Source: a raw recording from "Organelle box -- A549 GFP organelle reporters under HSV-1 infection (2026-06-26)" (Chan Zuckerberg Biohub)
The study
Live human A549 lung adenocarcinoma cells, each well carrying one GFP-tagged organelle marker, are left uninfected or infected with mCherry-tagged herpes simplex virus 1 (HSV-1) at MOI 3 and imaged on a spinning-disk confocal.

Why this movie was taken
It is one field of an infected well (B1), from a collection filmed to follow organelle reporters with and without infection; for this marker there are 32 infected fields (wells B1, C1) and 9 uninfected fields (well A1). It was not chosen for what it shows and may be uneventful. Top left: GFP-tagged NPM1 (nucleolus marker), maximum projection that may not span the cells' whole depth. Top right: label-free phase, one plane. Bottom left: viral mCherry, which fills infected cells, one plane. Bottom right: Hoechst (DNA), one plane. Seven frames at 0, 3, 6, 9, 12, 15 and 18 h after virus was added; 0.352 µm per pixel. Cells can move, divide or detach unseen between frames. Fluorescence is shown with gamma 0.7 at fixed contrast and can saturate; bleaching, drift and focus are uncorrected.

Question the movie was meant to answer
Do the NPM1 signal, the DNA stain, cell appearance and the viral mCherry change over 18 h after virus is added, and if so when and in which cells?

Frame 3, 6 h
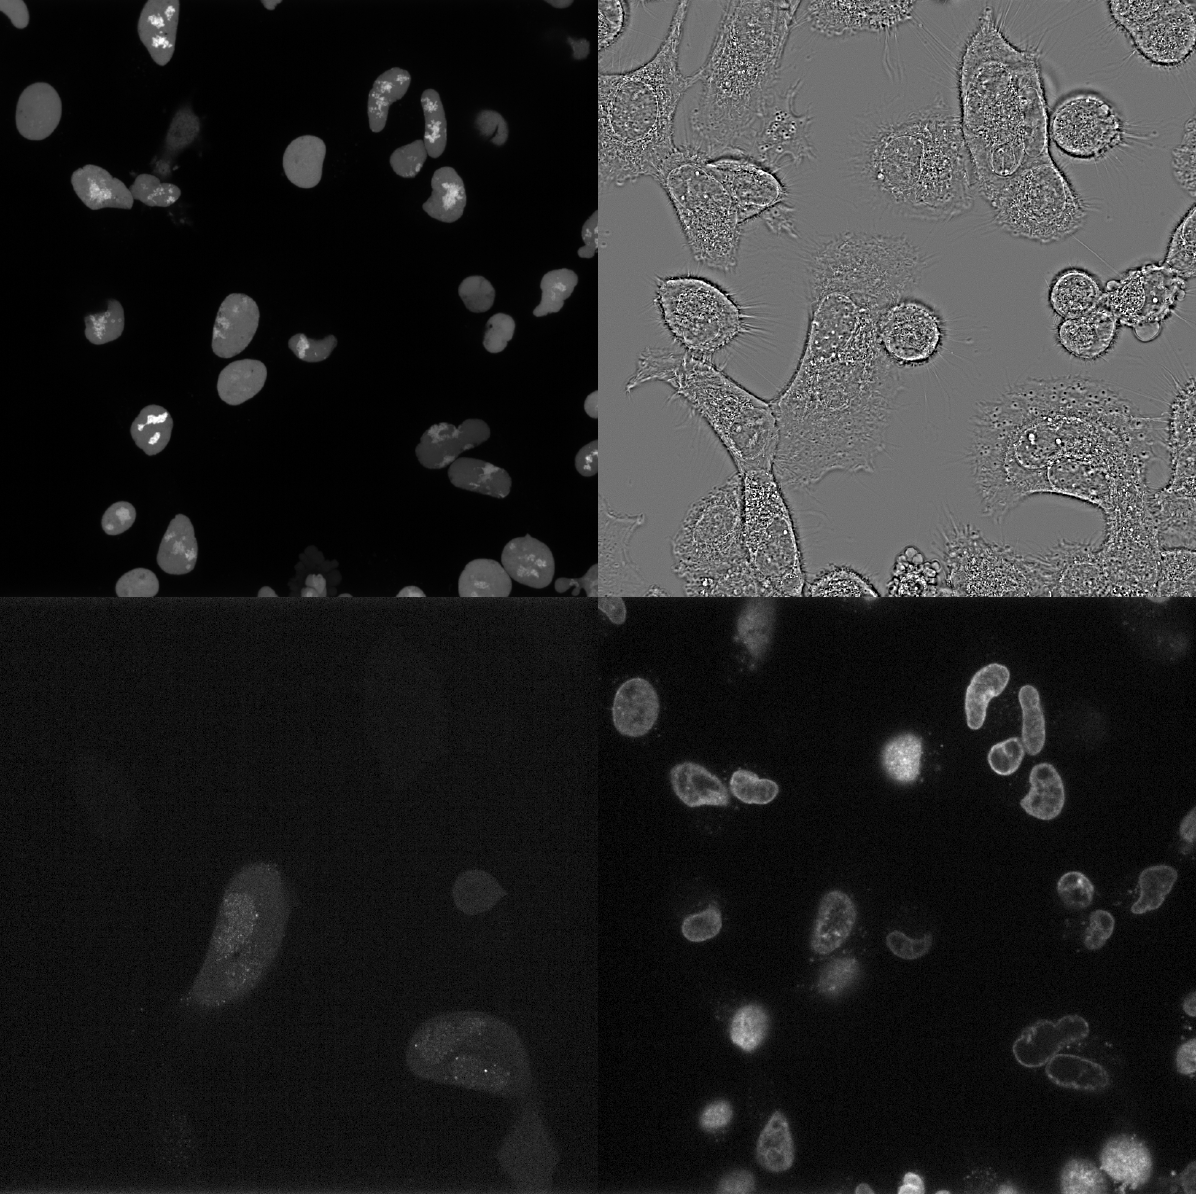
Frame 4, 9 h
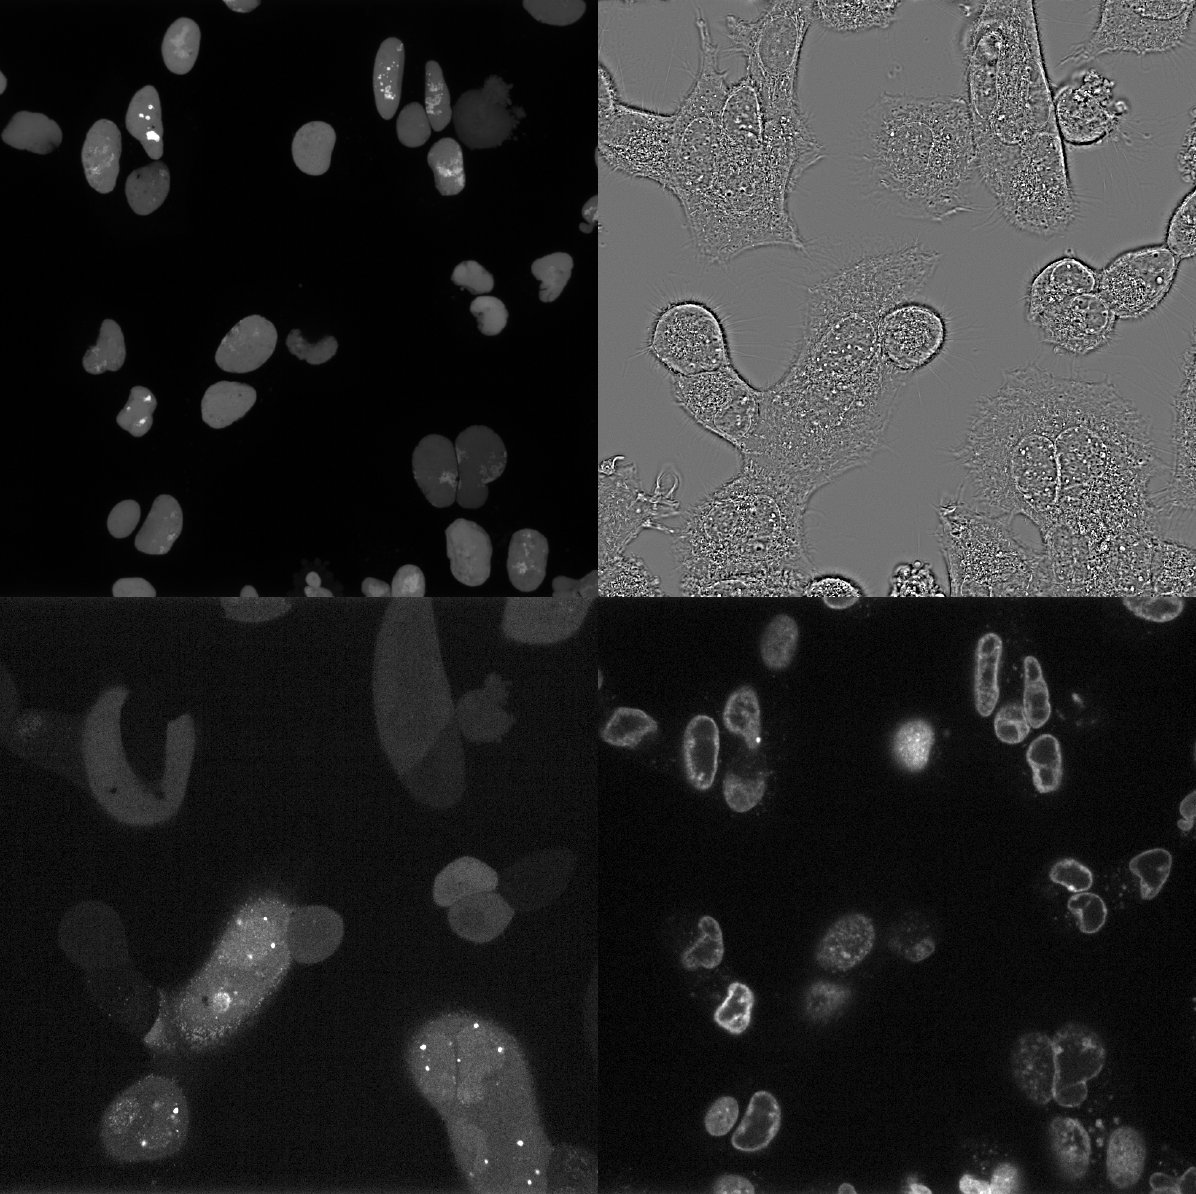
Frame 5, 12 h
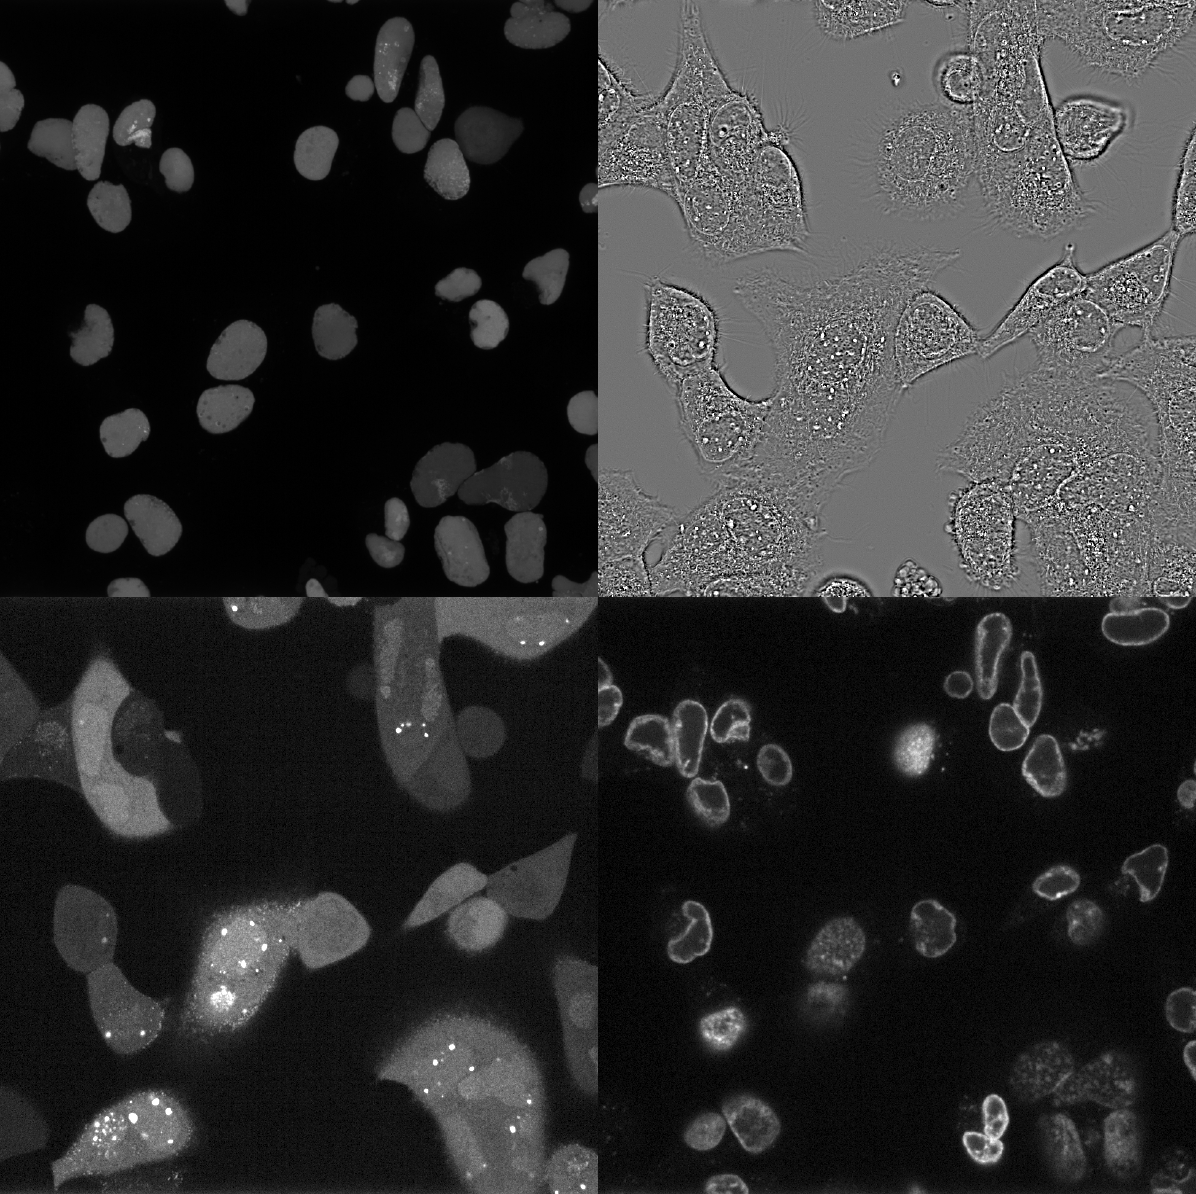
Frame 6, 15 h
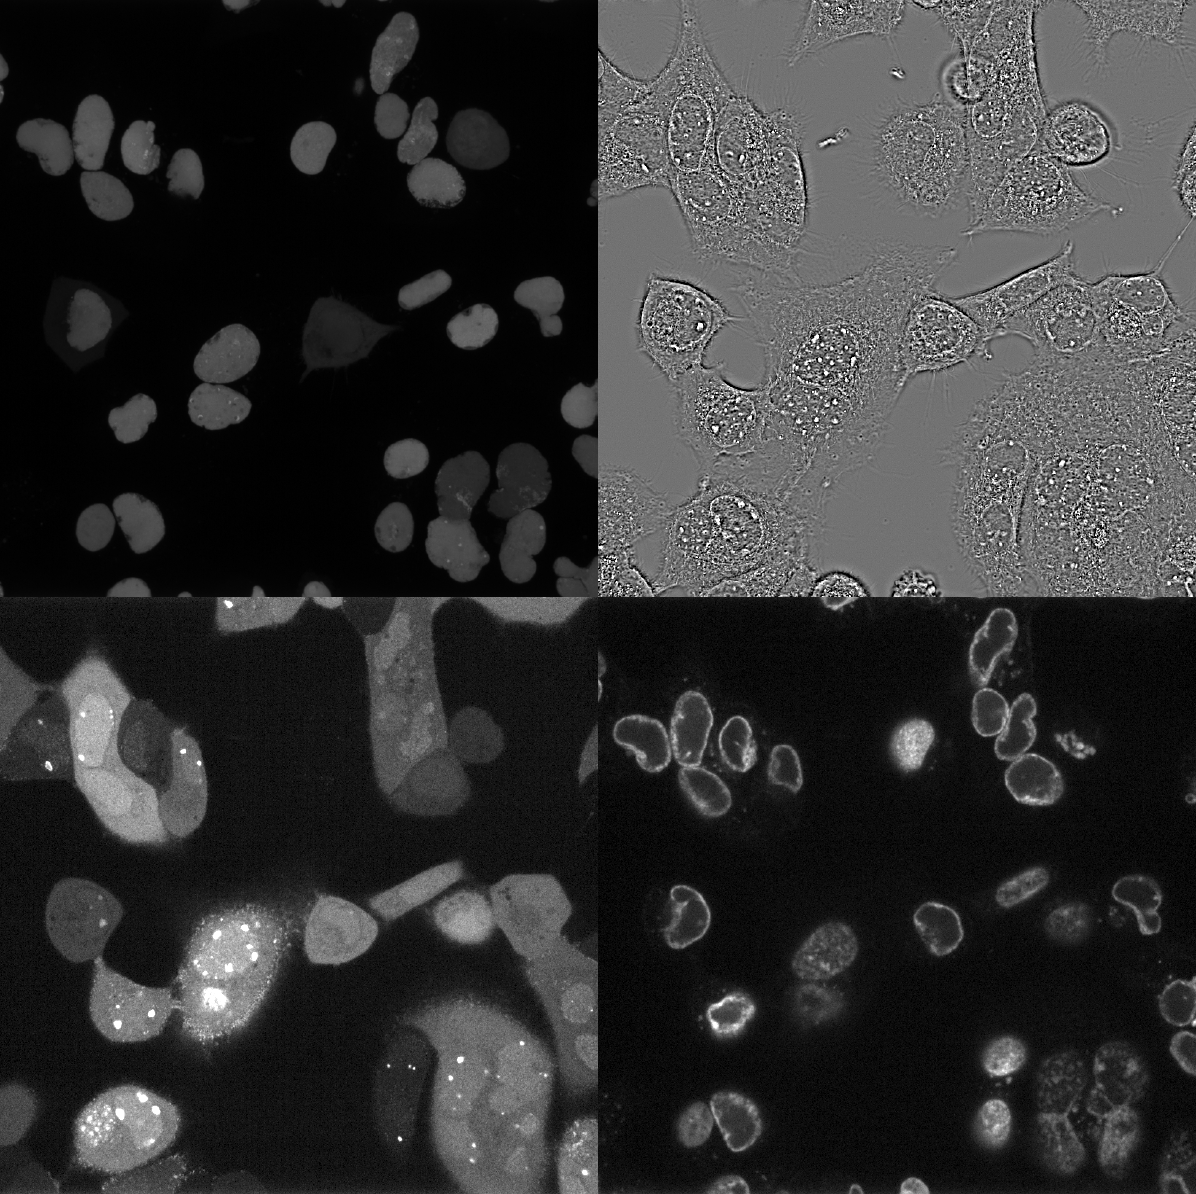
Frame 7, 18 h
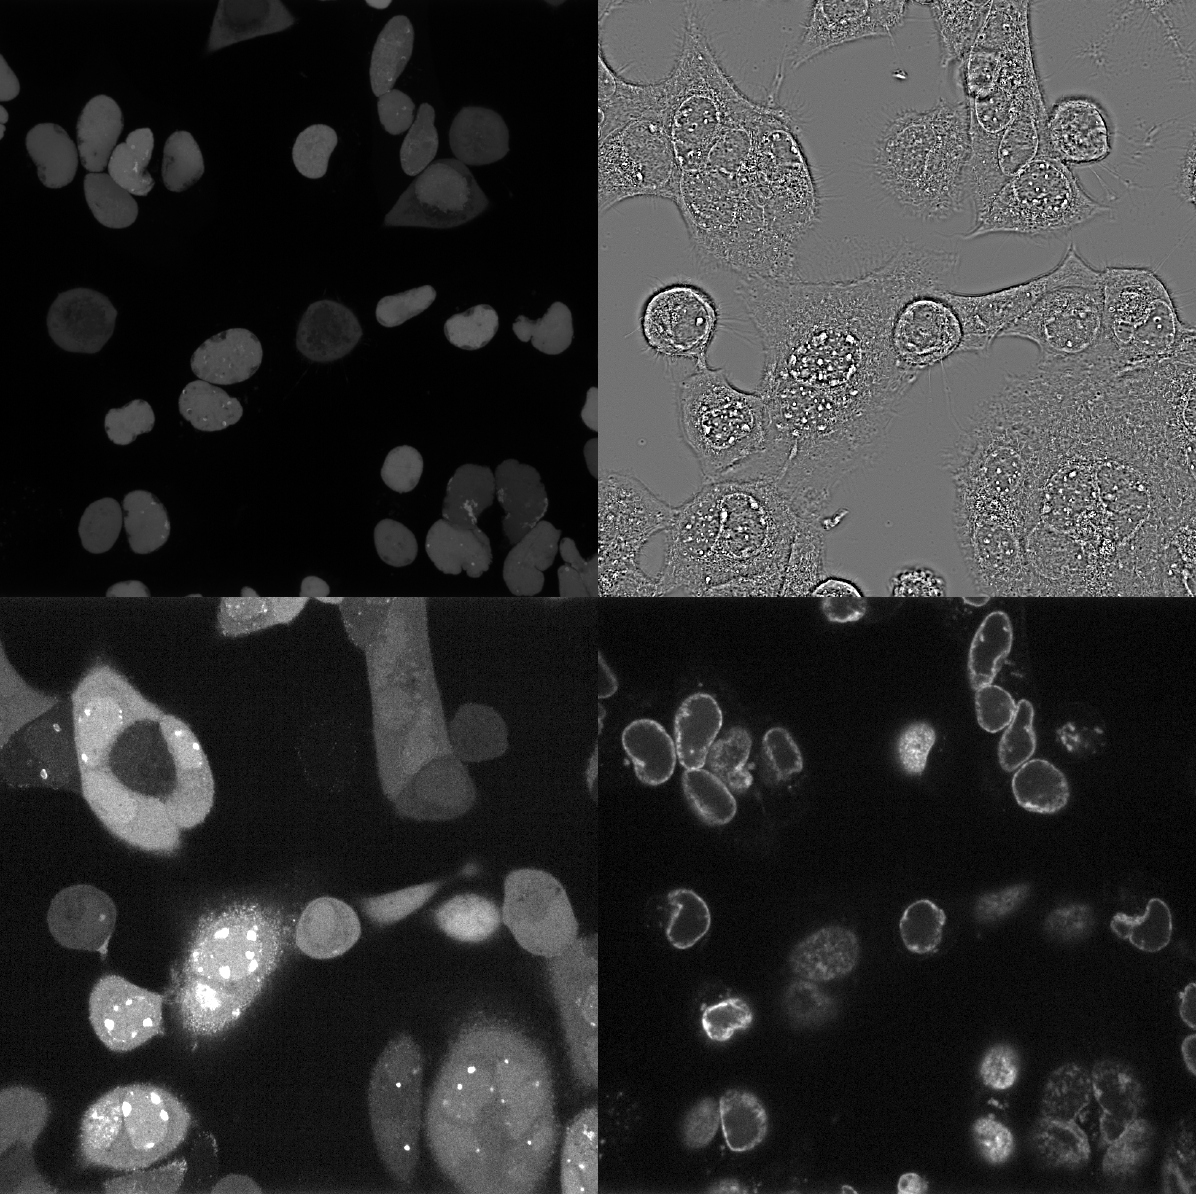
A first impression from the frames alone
NPM1 escapes from nuclei that keep a Hoechst rim and ends higher in cytoplasm than over the nucleus. Frames: the compact cell holds nuclear NPM1 at 12 h, has nearly equal levels at 15 h and cytoplasmic excess at 18 h. The left cell follows with a milder leak at 15 h and fuller escape at 18 h. Rims persist, and mCherry stays brighter over the nucleus in at least some of these cells. Escape does not follow mCherry level, since the brightest central cell retains nuclear NPM1. Inference: cytoplasmic excess is more than passive mixing through a ruptured envelope predicts, so altered import or export, cytoplasmic binding, or exclusion of NPM1 by nuclear viral compartments may act. This appears to be a distinct late step, separate from nucleolar dispersal.

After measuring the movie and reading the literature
Some infected nuclei abruptly lose NPM1 late
Between about 9 and 18 hours after herpes virus is added, some infected cells abruptly let the protein NPM1 out of the nucleus while the DNA rim stays in place; in one cell with three nuclei, two emptied to the cytoplasm's level while the third still held more, but whether the nuclear envelope breaks was not tested.

What was not tested comes first: there is no envelope, lamina or inert nuclear reporter here, and no access to the 3D stacks. Loss of nuclear retention is seen; its cause is inferred.

NPM1-GFP first spreads from nucleoli through the nucleus; hours later, in some infected cells, it leaves the nucleus. All 4 named cells leak by 18 h, and 3 of 4 end higher in cytoplasm (ratios 1.47, 1.39, 1.51). The triangular cell stays nuclear-rich at 0.46. Rims persist. Over four infected movies, of 9 leaking cells with usable masks 5 show excess, 2 equality and 2 less than the nucleus. Edge-inclusive rings give lower ratios, so the excess depends partly on method.

The escape recurs in 3 of 3 other infected movies from two wells. Full escape from a rimmed nucleus was seen in 0 of 2 uninfected movies, by eye. Control cytoplasmic NPM1 is common in dividing cells, persists over two frames in one irregular interphase-looking cell, and covers up to 4.66% of the field, so simple area does not separate the conditions.

The reader's inference that the excess is more than passive mixing predicts does not stand. Two uninfected mitotic cells, with no envelope, gave 1.44 and 1.08, about the range of leaked infected cells. Free mixing with some exclusion from a crowded nucleus is enough, though not proven.

One trinucleate cell of field_C_1_10 is the strongest clue. Nuclei at 167, 158, 148 at 15 h became 115, 45, 45 at 18 h, with cytoplasm rising from 2-4 to 36-49, and mCherry equal. A purely cell-wide change should act on all three. But it is one cell, its third nucleus also declined, one nucleus probably joined it later, and both nuclei of a binucleate cell looked alike.

Could the display have made this? A maximum projection does not add thickness, and over a nucleus it shows the brighter layer, so it should hide rather than create a dark nucleus if the stack spans both; it may not span the cell. Comparisons with mCherry and Hoechst are between a projection and single planes. Gamma was inverted, GFP was unsaturated in frames 5-7, and 3 h sampling hides the true speed.

The record has no paper. The nearest opened work shows pore dilation and possible envelope disruption in HSV-1-infected cells by electron microscopy (PMC6584977); UL24-dependent NPM1 redistribution is also known (PMC3019417). What remains as possibly new is the live timing and the single case of unequal nuclei; older key papers were not accessible.

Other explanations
(a) Cell-wide transport change (import off, export up): about 20% as sole cause. For: NPM1 shuttles (PMC4704560); spilled NPM1 is not re-imported within 3 h; the binucleate cell's nuclei are alike. Against: the unequal trinucleate cell.
(b) Cytoplasmic retention by a viral or RNA partner such as US11, which binds NPM1 (PMC4704560): about 5% as trigger. For: C/N up to 1.5 in some cells. Against: similar excess in an uninfected mitotic cell; 2 of 9 leaked cells end equal.
(c) Exclusion by replication compartments as trigger: about 3%, though it may shape the final ratio. For: dark patches over the compact nucleus. Against: NPM1 stays nuclear for hours in rimmed nuclei.
(d) Mitosis or early G1: about 4% for the rimmed cells. It explains most control cells; the four named cells show no condensed chromosomes or daughter pairs.
(e) Cell death or detachment: about 8%. For: compact and left cells are rounded at 18 h. Against: flat leaking cells elsewhere and mCherry retained. No death marker.
Projection artefact: very unlikely for the escape itself.

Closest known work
Nearest opened: PMC6584977 (passages), HSV-1 in Vero cells: dilated nuclear pores (to 400 nm at 16 h), possible membrane disruption with nuclear material protruding at 12-16 h, facilitated by Us3. Same virus, same time window, ready mechanism. Different: fixed cells; no NPM1 or live loss of nuclear retention in the passages read. It cites earlier reports of envelope breakdown in herpesvirus infection (Maric 2014, Grimm 2012, Schulz 2015; not opened).
PMC3019417 (opened in full): UL24 is needed for and sufficient for B23/NPM1 redistribution in HSV-1 infection. Different: a meeting abstract that describes no escape to the cytoplasm.
PMC10535440 (passages): UL24 shuttles and drives B23 redistribution; no late cytoplasmic NPM1 in the passages read. It cites the Lymberopoulos 2011 Virology paper on B23 dispersal and nuclear egress, which I did not find in the open collection.
PMC4704560 (passages): US11 binds NPM1; biochemistry and transfected cells.
PMC7575006 (opening only): circovirus moves NPM1 to nucleoplasm and cytoplasm; different virus.
Left as possibly new: live timing of NPM1 escape as a step after nucleolar dispersal, and unequal nuclei in one cell (n = 1).

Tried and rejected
Automatic nucleus/ring detection: missed the compact and left cells that are plainly visible, so its low counts carry no weight. Area and number of cytoplasm-level GFP regions: came out against a simple infected/control separation. Hand-seeded rings: gave lower ratios (compact 1.10, left 1.24, against 1.47 and 1.39) because rings include thin cell edges; many other cells read 0.5-0.9 there, so the size of the excess depends on the method. Merged masks in a check (areas above 5,000) were dropped, including the triangular cell's. Hand patches: one meant for the left cell's cytoplasm fell on the rim (38, below its nucleus at 47), one for the triangular cell fell outside it, and one 15 h patch of the binucleate cell fell on a nucleus. The top-cell patch at (215,40) has GFP 73 but mCherry 19, showing that the projection and the single mCherry plane do not cover the same footprint. No percentage of leaking cells and no mCherry correlation is claimed.

